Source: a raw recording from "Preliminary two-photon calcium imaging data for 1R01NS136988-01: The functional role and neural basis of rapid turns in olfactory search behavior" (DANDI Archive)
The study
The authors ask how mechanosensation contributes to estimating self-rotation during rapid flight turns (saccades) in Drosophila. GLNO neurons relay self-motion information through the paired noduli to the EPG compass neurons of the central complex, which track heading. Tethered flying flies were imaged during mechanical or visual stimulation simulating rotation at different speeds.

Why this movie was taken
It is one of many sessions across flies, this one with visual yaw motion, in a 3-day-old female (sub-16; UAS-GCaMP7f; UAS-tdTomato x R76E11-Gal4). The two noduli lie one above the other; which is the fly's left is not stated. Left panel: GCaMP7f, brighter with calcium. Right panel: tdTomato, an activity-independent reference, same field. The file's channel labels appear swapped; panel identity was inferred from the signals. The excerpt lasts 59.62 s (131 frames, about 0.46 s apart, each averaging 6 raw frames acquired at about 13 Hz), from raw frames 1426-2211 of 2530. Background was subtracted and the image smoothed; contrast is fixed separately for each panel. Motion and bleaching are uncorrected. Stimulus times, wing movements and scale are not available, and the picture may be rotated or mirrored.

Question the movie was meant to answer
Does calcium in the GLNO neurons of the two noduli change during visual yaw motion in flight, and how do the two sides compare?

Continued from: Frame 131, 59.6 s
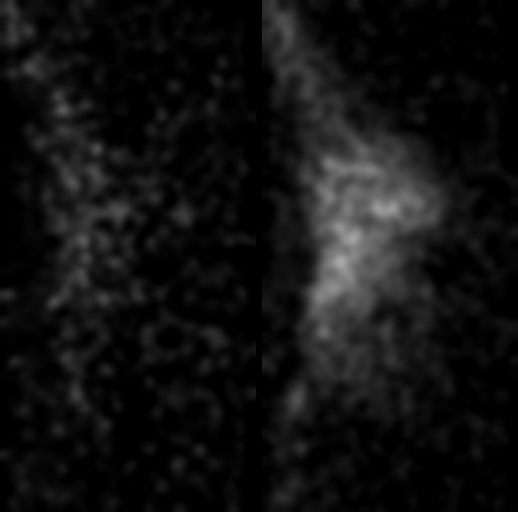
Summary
GLNO neurons carry self-motion signals into the paired noduli. In other work, their targets there, the PEN neurons (PMC9477501), shift the EPG compass bump (PMC5440168), so an imbalance between the noduli could report turn direction and speed.

Over this minute, GLNO calcium was raised mostly in one nodulus at a time and switched sides repeatedly. The upper nodulus was active at 0-3.2 s, then with varying strength at 7.8-16.1 s and 21.1-24.8 s. The lower nodulus took over at 4.1-6.9 s and 17.0-20.6 s. After a joint lull near 25 s, the sides alternated faster (lower at 26.6 s, upper at 28.0-28.4 s), with the lower then strongly active at 29.4-31.6 s. The upper held for about six seconds (32.6-38.5 s) and the lower, unevenly, for about five (39.9-44.9 s). The upper returned at 45.4-52.7 s with one brief lull, the lower at 53.2-56.0 s and the upper at 56.9-57.8 s, before both fell quiet. tdTomato varied with movement and lost about a quarter over the minute, but did not reproduce the alternation, so changing firing and calcium entry probably explain most of it.

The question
The movie answers this partly. GLNO calcium clearly changes in both noduli, and the sides are mostly out of step (correlation about -0.7 after allowing for tdTomato). The upper nodulus dominates at 9.6 s and the lower at 29.4 s; both hold moderate calcium during the handover at 45.4 s, and both are quiet at 59.6 s with tdTomato still marking them. Neither side is permanently dominant, and strong joint activity never appears. Five other sessions of the dataset alternate too, though less strictly in this fly's other session. This fits opposite turn tuning.

Whether visual yaw causes the changes remains unanswered, because stimulus times, wing movements and left-right identity are missing. PEN activity flips between the noduli in the same way when flies turn in darkness (PMC5440168), so self-steering is a serious alternative. Amplitudes should be compared cautiously, since motion is uncorrected and tdTomato labelling is uneven.

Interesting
1. Both noduli can be quiet together (25.2-25.7 and 58.7-59.6 s), so quiet on one side does not always release the other. This argues against a strict seesaw, but at most handovers one side falls as the other rises within the frame interval and sensor lag, so inhibition between the sides remains possible. Confidence is low to moderate, as weak calcium may be missed. Silencing one side's GLNO neurons while imaging the other would test it.

2. Episodes often end abruptly. Each lower-side episode lost roughly half or more of its rise within one frame interval of about half a second, and the upper side did so at 25.2 and 53.2 s, but other upper episodes (near 16, 47 and 58 s) faded over about a second. Sudden and gradual withdrawal of drive could reflect how a turn ends. Confidence is low to moderate, because sensor decay and focus shape these falls. Faster imaging with voltage recording and known yaw speed would help.

3. Episodes last from about one second to eight, some with lapses and renewed surges on the same side. This could reflect spontaneous steering bouts or varied visual motion. The irregularity is clear, its cause unknown; aligning calcium with wingbeat and stimulus records, including flight in darkness, would separate them.

